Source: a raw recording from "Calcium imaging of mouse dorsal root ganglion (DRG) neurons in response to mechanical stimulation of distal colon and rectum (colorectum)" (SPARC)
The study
The authors image dorsal root ganglia (DRGs) still connected to the mouse colorectum ex vivo, in 32–34°C Krebs solution, to characterise sensory neurons' responses to mechanical and chemical stimulation of the gut and map where these neurons lie.

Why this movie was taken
It is one of many recordings, not chosen for its content. It shows a T13 DRG from a zymosan-group mouse (sex and age not given). VGLUT2 sensory neurons express GCaMP6f (brighter when calcium rises); few neurons in a ganglion serve the colon. Judging from the file name, the stimulus is probably graded colorectal distension (15 to 60 mmHg); onset times are not recorded. Left: widefield fluorescence, reduced in size. Right: the same field, aligned, showing each spot's rise over its baseline relative to its surroundings (black none, white 6%), lightly smoothed in space and time. This panel hides field-wide changes; focus shifts, movement or debris can also light it up, and rings or crescents during shifts are probably dust. The 175 frames are one in 7 of 1225, so brief events can be missed. No time stamps (complete recordings of this series last about 30–35 s) or scale.

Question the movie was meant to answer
Do any neurons in this ganglion change their calcium signal during the recording, and if so, where, when and for how long?

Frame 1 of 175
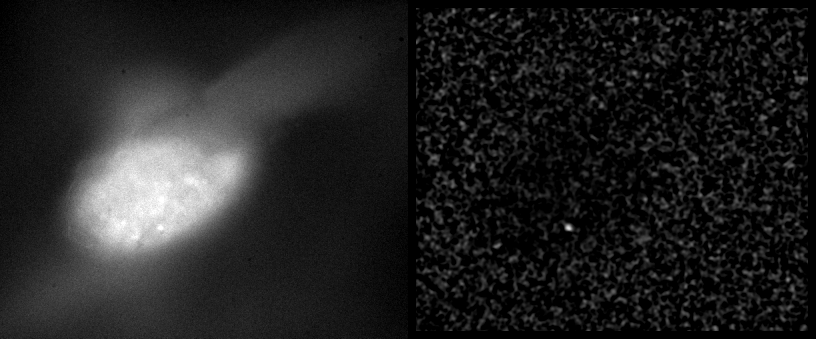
The T13 dorsal root ganglion holds the cell bodies of sensory neurons whose peripheral axons run to body wall and viscera, a few of them to the colorectum, and whose central axons enter the spinal cord. Here it forms a bright oval packed with somata, continuous with dimmer nerve tracts at both ends. Distension probably opens mechanosensitive channels in colonic endings. The resulting spikes travel to the ganglion and can invade the soma, where voltage-gated calcium channels let calcium in and GCaMP6f brightens; the signal then decays over a second or so as calcium is pumped out and buffered. The recording therefore asks which few VGLUT2 neurons serve the gut, in a mouse whose endings may have been sensitised by zymosan.

Most neurons are at rest: the ganglion's overall glow is resting GCaMP6f fluorescence and out-of-focus light, and the change map over it is nearly flat. One small spot near the lower margin is the exception, already well above its baseline and coinciding with one of the brightest compact profiles there. It is probably a neuron with raised calcium, either firing spontaneously or already driven by the gut, since stimulus onset is unknown. A single frame cannot exclude slight movement of a bright cell or debris; a decay in place would favour calcium.

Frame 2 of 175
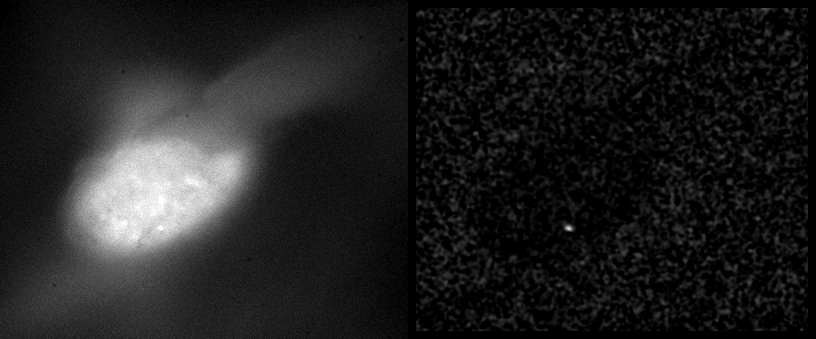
The same neuron near the lower margin still holds its calcium above baseline, while no other soma has clearly joined it. Its spot stays in place at similar strength, perhaps slightly smaller, and still overlies a compact bright profile in the ganglion. If the recording lasts the usual 30–35 s, only about 0.2 s has passed. GCaMP6f transients in cell bodies typically fade over several tenths of a second or longer, so this persistence could be the slow tail of one burst or continued firing that keeps calcium entering.

Staying in place makes random noise unlikely, but does not yet separate calcium from a small displacement of a bright cell; a later decay without movement would help. The rest of the ganglion remains flat, and the fainter speckle elsewhere is noise rather than neuronal activity. So far there is no sign of a wider response to distension.

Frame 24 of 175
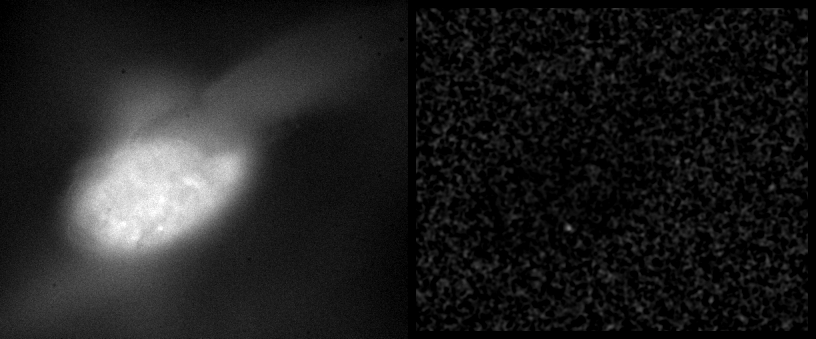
The neuron near the lower margin is slowly losing its extra calcium signal. Its spot fades in place to roughly half its starting strength by now. If the recording lasts 30–35 s, that is about 4 s, whereas GCaMP6f in DRG somata usually returns to baseline within 1–2 s of a spike [PMC6513768]. The cell was therefore probably firing at a declining rate, with calcium clearance gradually outpacing entry. Other compact somata keep their brightness and contrast, so a ganglion-wide loss of focus does not explain the decline; faster bleaching of this one profile still could.

A second neuron may have responded briefly. A fainter, broader patch appears in the upper central ganglion, near the elongated bright profile, from about frame 5, stays up through frames 9–16 and has faded almost into the noise by now. Its rise and fall over about 3 s fits a small burst in a soma slightly out of focus, but it is weak. A still fainter smear on the lower margin, on the far side of the dark cleft from the first neuron, shows between about frames 13 and 21; it is barely above noise and I would not count it yet. No wider recruitment is visible.

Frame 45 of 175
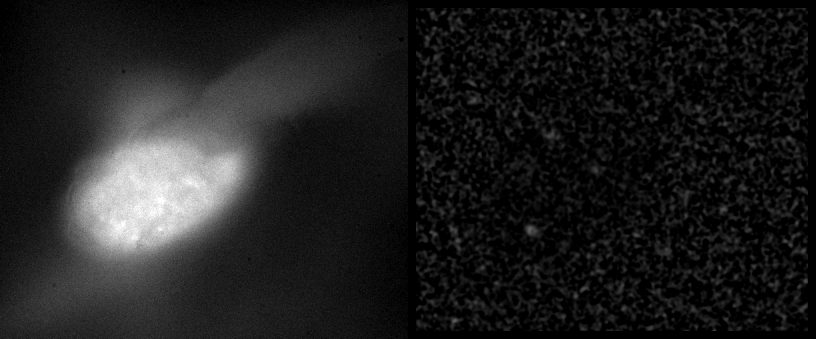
A second neuron has probably begun to fire, and it builds up gradually rather than switching on. The first neuron's signal lingers through about frame 31–35, then sinks into the noise around frame 38, roughly 7 s into a 30–35 s recording. At about that moment a broader spot starts to rise farther along the lower margin, just outward of a bright compact profile. It is faint at frame 41 and clear by 44–45, a climb of about 1.3 s so far. Its size fits a cell body, perhaps slightly out of focus. A slow climb suits repeated spikes whose calcium transients add up, as GCaMP6f does in DRG somata above about 0.5 Hz [PMC6513768]; distension could be the drive.

The caution is movement. From about frame 39 the image begins to jitter slightly, and weaker spots flash up near frame 44 in the ganglion and at or beyond its edge, where a responding soma is unlikely. The rise starts a frame or two before this jitter, and other compact somata keep their contrast, so a loss of focus is not the cause. The first neuron does dim further as the jitter begins, so part of that last drop may be displacement. I would not count the weaker spots as neurons.

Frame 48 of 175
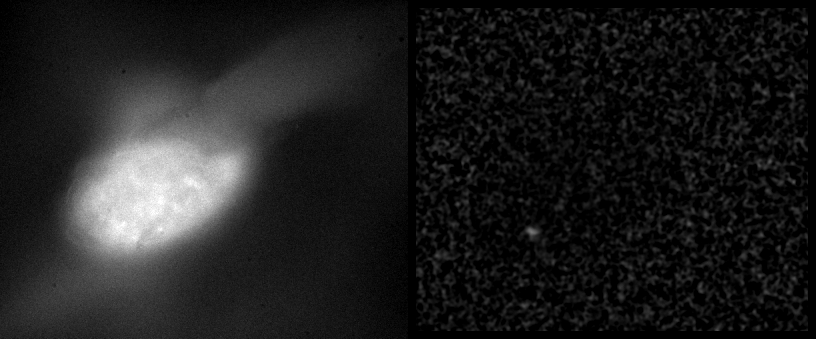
The newly active neuron on the lower margin is still gaining calcium, and it is now the only clear responder. Its signal stays in place and strengthens a little over about 0.5 s, if the recording lasts 30–35 s, while the weaker spots that appeared with it vanish almost at once. Those were therefore probably movement or noise, not co-recruited neurons.

The image jumps slightly back during these frames, yet the signal neither jumps nor disappears. The first neuron, a bright compact cell nearby, shows no comparable rise. Both points favour real calcium entry over displacement. A continuing rise means that calcium still enters faster than pumps and buffers remove it, so spikes are probably still arriving. Such sparse recruitment fits a ganglion with few colonic afferents, but without stimulus timing the drive could equally be spontaneous.

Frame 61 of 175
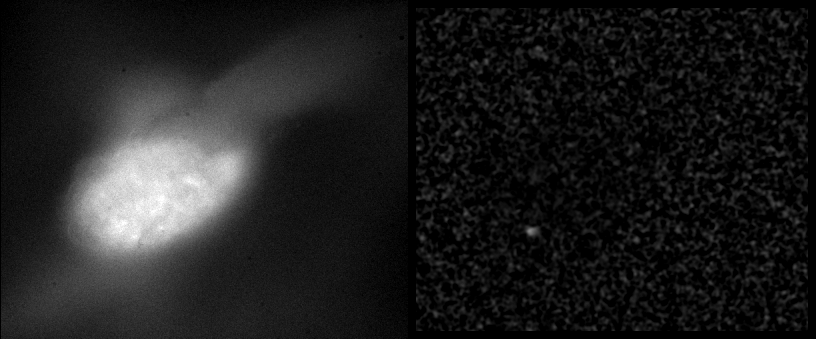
The newly active neuron on the lower margin raises its calcium further and then holds it, so it is probably still firing. Its signal stays in the same place, climbs until about frame 55 and then levels off, roughly 4 s after it first appeared if the recording lasts 30–35 s. GCaMP6f in DRG somata usually returns to baseline within 1–2 s [PMC6513768]. A climb into a plateau therefore suggests repeated spikes whose transients fuse, with voltage-gated channels letting calcium in about as fast as pumps and buffers remove it. A slowly adapting colonic afferent held under distension could fire this way; rectal afferent endings in mouse colon discharge for as long as stretch is held [PMC3791392]. So could a spontaneously active cell.

Movement explains this less well than before. The image jitters by small steps throughout these frames, but the signal does not follow the steps, and the bright neighbours show no matching rise. No other neuron joins it; faint spots elsewhere do not persist.

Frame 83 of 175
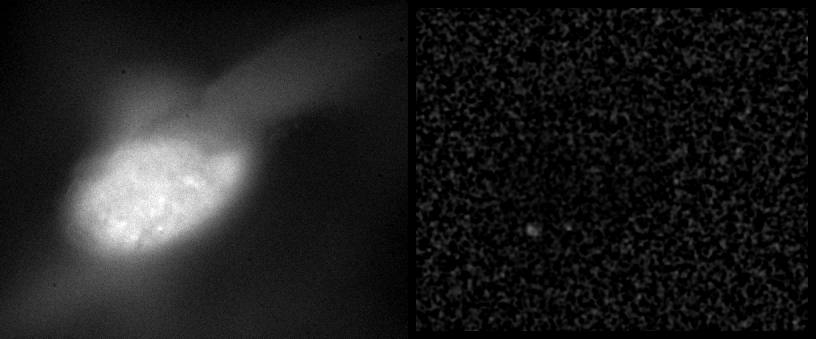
The main responder on the lower margin still holds raised calcium, now about 8 s after it appeared if the recording lasts 30–35 s, but its signal is easing. It stays strong until about frame 69, drops by a fifth to a quarter by frame 72 and then sags to about two thirds of its plateau by frame 83. Its firing has probably slowed, so calcium entry no longer fully matches clearance. Slowly adapting stretch-sensitive afferents could behave this way during held distension, though a cell firing by itself could too. Other somata keep their contrast, so refocusing is not a good explanation.

A second, smaller signal returns at the neuron that was active at the start, building from about frame 68, clear by 76 and persisting weakly in place to frame 83. That soma regains much of its early brightness while its neighbours do not change, so it may be firing again. The return begins just as the image stops jittering and settles, however, so a small displacement of this compact cell could contribute, and I rate it as tentative. No other neuron shows a lasting rise.

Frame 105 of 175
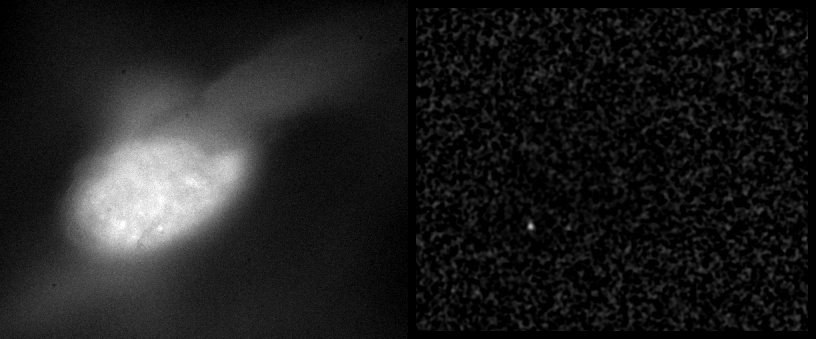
The main responder is losing its raised calcium while a smaller signal rises beside it, overlapping its inner edge. The broad, soma-sized rise declines steadily, to under half its plateau by about frame 94 and nearly gone by frame 105, some 12 s after it began if the recording lasts 30–35 s. The smaller signal starts around frame 85, before the broad one has faded. It grows over about 1.5 s to a first peak near frame 94, dips around 100–101 and climbs again by 105. It sits on the compact bright profile, which brightens clearly itself.

Calcium clearance in one soma should dim its signal in place, not shrink and shift it by about half a cell width. The simplest reading is two cells: the broad responder, perhaps slightly deeper, ending its firing, and the compact one becoming active. The ganglion stays steady until about frame 105, so movement does not explain the handover.

The first neuron's weak signal dips near frame 90 but returns and is still visible around frames 94–104, so its second active period lasts about 6 s. A faint broad patch at the ganglion's upper edge around frames 97–104 is too weak to call a neuron.

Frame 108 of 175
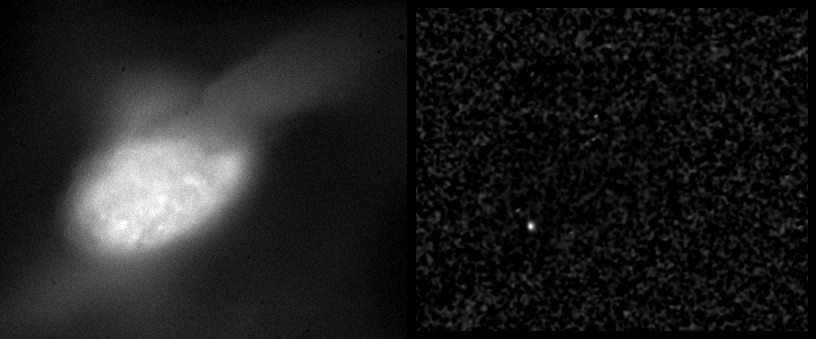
The small neuron on the lower margin keeps gaining calcium, adding to a rise already under way before these frames. Its signal strengthens smoothly through 106, 107 and 108, about 0.5 s in all if the recording lasts 30–35 s, and stays fixed over the compact bright profile. Further spikes reopening voltage-gated calcium channels in this soma would produce such a climb.

The ganglion also shifts against the optics at this moment, by about a third of this spot's width. Tiny spots appear with it along the ganglion's upper edge, beside the first neuron and at the dark speck near the nerve, and these mark dust rather than cells. The shift may add a little to the signal, but it cannot have started it, and other compact somata neither brighten nor lose contrast. Calcium is therefore the better explanation. The neuron active at the start loses its weak signal as the shift occurs; a dust mark lies right beside it, so this drop cannot be read as the end of its firing. No other cell joins.

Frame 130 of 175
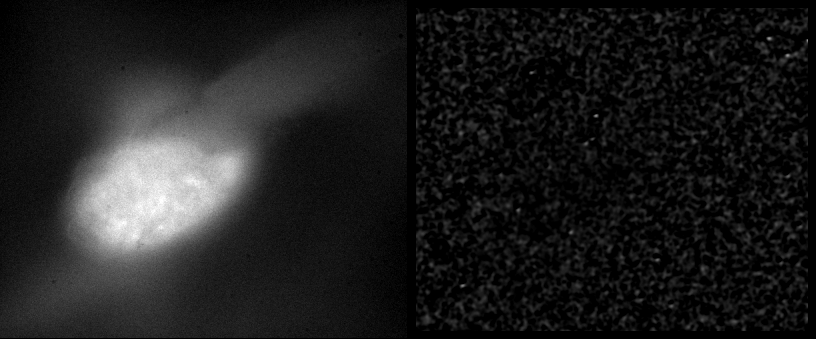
The small neuron on the lower margin is ending its burst, with calcium clearance overtaking entry. Its signal strengthens slightly to about frame 115, then fades in place through frames 119, 123 and 126 and is lost in the noise by 130. If the recording lasts 30–35 s, that is a decline of about 2.5 s, closing roughly 8 s of raised calcium in this cell. Spikes probably kept calcium channels opening, then slowed or stopped, leaving pumps and buffers to restore rest.

The tiny specks that appeared with the tissue shift persist while the neuron dims, and some lie off the ganglion, so they are dust marking a displacement that is still present. The neuron returns to its earlier brightness with the ganglion still displaced, so the displacement was not what made it bright. Other compact somata hold their contrast throughout, which also argues against gradual defocus. The first neuron stays near the lower end of its brightness, and no other neuron responds.

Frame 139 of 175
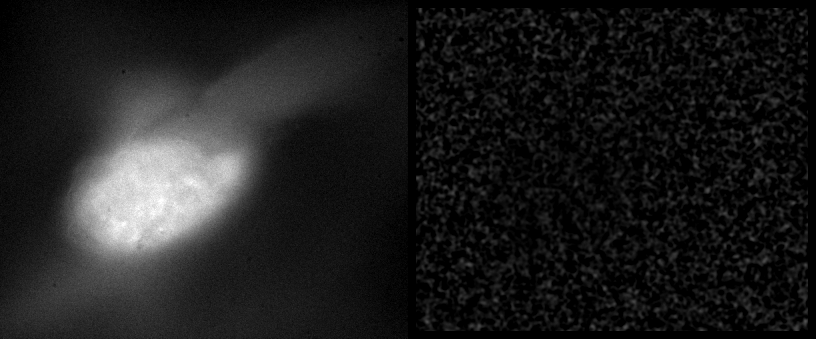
No neuron in the ganglion shows calcium above its baseline now; the cells that responded earlier along the lower margin give no signal through frame 139. At least 1.5 s of quiet, if the recording lasts 30–35 s, suggests that the two overlapping responders have stopped firing or fire too little to detect, and that pumps and buffers have restored resting calcium. The compact neuron active at the start goes on dimming, to below the level it held before.

What also changes is the tissue's position. The tiny specks on and off the ganglion weaken together by frame 133 and are nearly gone by 135, as the preparation slides back over a few frames and dust marks realign. The shift therefore lasted about 5–6 s. The small neuron faded before this return, so its decline does not follow the displacement. Easing of gut distension could produce both the return and the quiet, but that is a guess without stimulus timing.

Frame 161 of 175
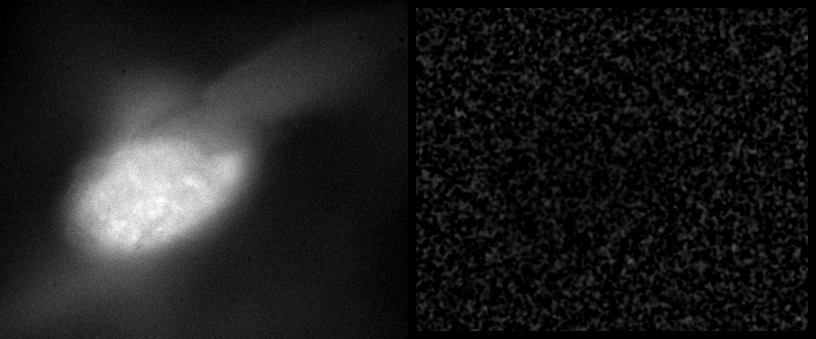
The responders on the lower margin stay silent through frame 161. This adds about 4 s of quiet if the recording lasts 30–35 s, or nearly 6 s since the small neuron faded. That is long compared with the 1–2 s GCaMP6f usually needs to return to baseline in DRG somata [PMC6513768], so a slow indicator tail is not hiding continued strong firing. If gut distension was the drive, it may have ended or the endings may have adapted; the frames cannot tell these apart.

The compact neuron active at the start behaves differently. It dims to about half its starting brightness above the surroundings around frames 145–150, its lowest so far, and then partly recovers by 161. The change map shows only rises, so this dip leaves it blank. Neighbouring somata do not dim with it, so loss of focus across the ganglion is not the cause. The cell could have paused firing that kept its calcium up until now, or moved slightly in depth by itself. A faint patch in the upper central ganglion around frames 144–148, where one was seen early on, is barely above noise.

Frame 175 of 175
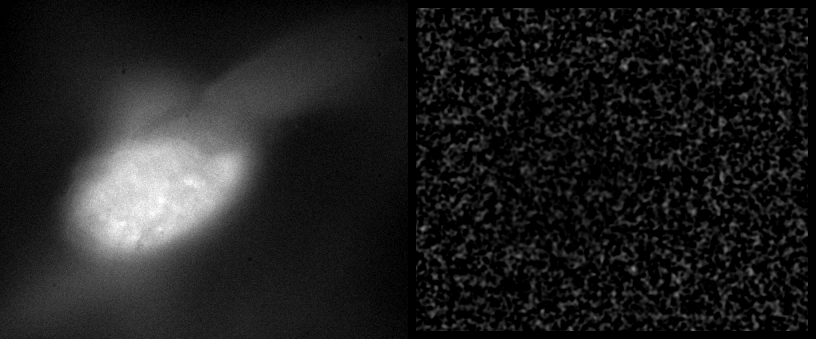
The ganglion ends the recording at rest: no soma raises its calcium clearly above noise. The compact neuron active at the start climbs a little further from its recent dip, to about four fifths of its starting brightness, with at most a faint flicker near frame 169. The two overlapping responders on the lower margin stay silent. The whole field grows grainier in the last frame, on and off the tissue alike, probably because the smoothing has fewer frames to average at the end, so it is not recruitment.

The quiet now spans about 8 s, if the recording lasts 30–35 s. Clear activity was confined to the first three quarters, in probably two or three neighbouring neurons. A compact one faded over the first 6–7 s and was weakly raised again at about frames 68–105. A broader one rose from about frame 38, held a plateau to 69 and was nearly gone by 105. A small one beside it was raised from about frame 85 to 126. The last two overlap, so their separate identities remain uncertain, but neither follows the tissue's movement. Such sparse activity fits few colonic afferents, but without stimulus timing it cannot be tied to distension.

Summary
VGLUT2 sensory neurons carry signals from colorectal endings past their cell bodies to the spinal cord. Spikes invading a soma open calcium channels, and GCaMP6f brightens until calcium is cleared, usually within 1–2 s in DRG somata [PMC6513768]. Most of this ganglion stayed at rest. Times assume a 30–35 s recording.

A small, bright neuron near the lower margin began above baseline and faded by about frame 38 (7 s). A second, broader signal on the same margin built up gradually from about frame 38 to 55 (7–10 s), held until about 69 (12–13 s), then declined and was nearly gone by 105 (19 s). This resembles sustained firing that then slowed. A smaller point overlapping it rose from about frame 85, peaked near 115 and was lost by 130 (15–23 s). The two overlapping responders were silent from frame 130 onward.

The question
Largely answered for where, when and how long; not for why. Two overlapping sites on the lower margin probably changed their calcium: the broad one from about frame 38 to 100–105 (some 12 s) and the small one from about 85 to 126–130 (some 8 s). They may be two neurons, or one cell and its out-of-focus surround. Neither is explained by focus, because other somata kept their contrast. Neither is explained by movement: the small one began about 20 frames before the tissue shift at 106 and ended while the shift persisted. In a companion recording of this ganglion, probably at another focal layer, a soma at the same place as the small one also switches on and stays raised.

The neuron beside them (frames 1–35, weakly about 68–105) is less certain. Its brightness changes while its neighbours' does not, falling to about half near frames 145–150 and partly recovering. However, some of its changes coincide with image shifts, and a dust mark lies next to it. A patch in the upper central ganglion (frames 5–20) is weak. Stimulus timing is missing, so no response can be assigned to distension.

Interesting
1. The broad responder climbed over about 3 s and then held a plateau. Summing transients from repeated spikes could do this, in a slowly adapting afferent or a spontaneously active, sensitised cell. Fairly sure of calcium, unsure of the drive. Test: repeat timed distension with pressure recording, then block conduction in the colonic nerve.

2. The responders lie close together, and one rose as its neighbour declined. They could share a target or be coupled through satellite glia, whose gap-junction coupling increases after colonic inflammation in mice [PMC4602093]. Low confidence: there are few cells, and their starts differ, giving no direct evidence of coupling. Test: retrograde tracing from colon, and gap-junction block in zymosan and control mice.

3. The compact neuron active at the start is brighter than its neighbours for most of the recording, then dims well below its usual level for a few seconds. It could fire tonically and pause, or move in depth by itself. Other bright somata hold steady and could owe their brightness to strong GCaMP6f expression, damage or autofluorescence. The dip is clear, its cause unknown. Test: calcium-insensitive excitation, a viability dye and tetrodotoxin, with depth tracked by confocal stacks.

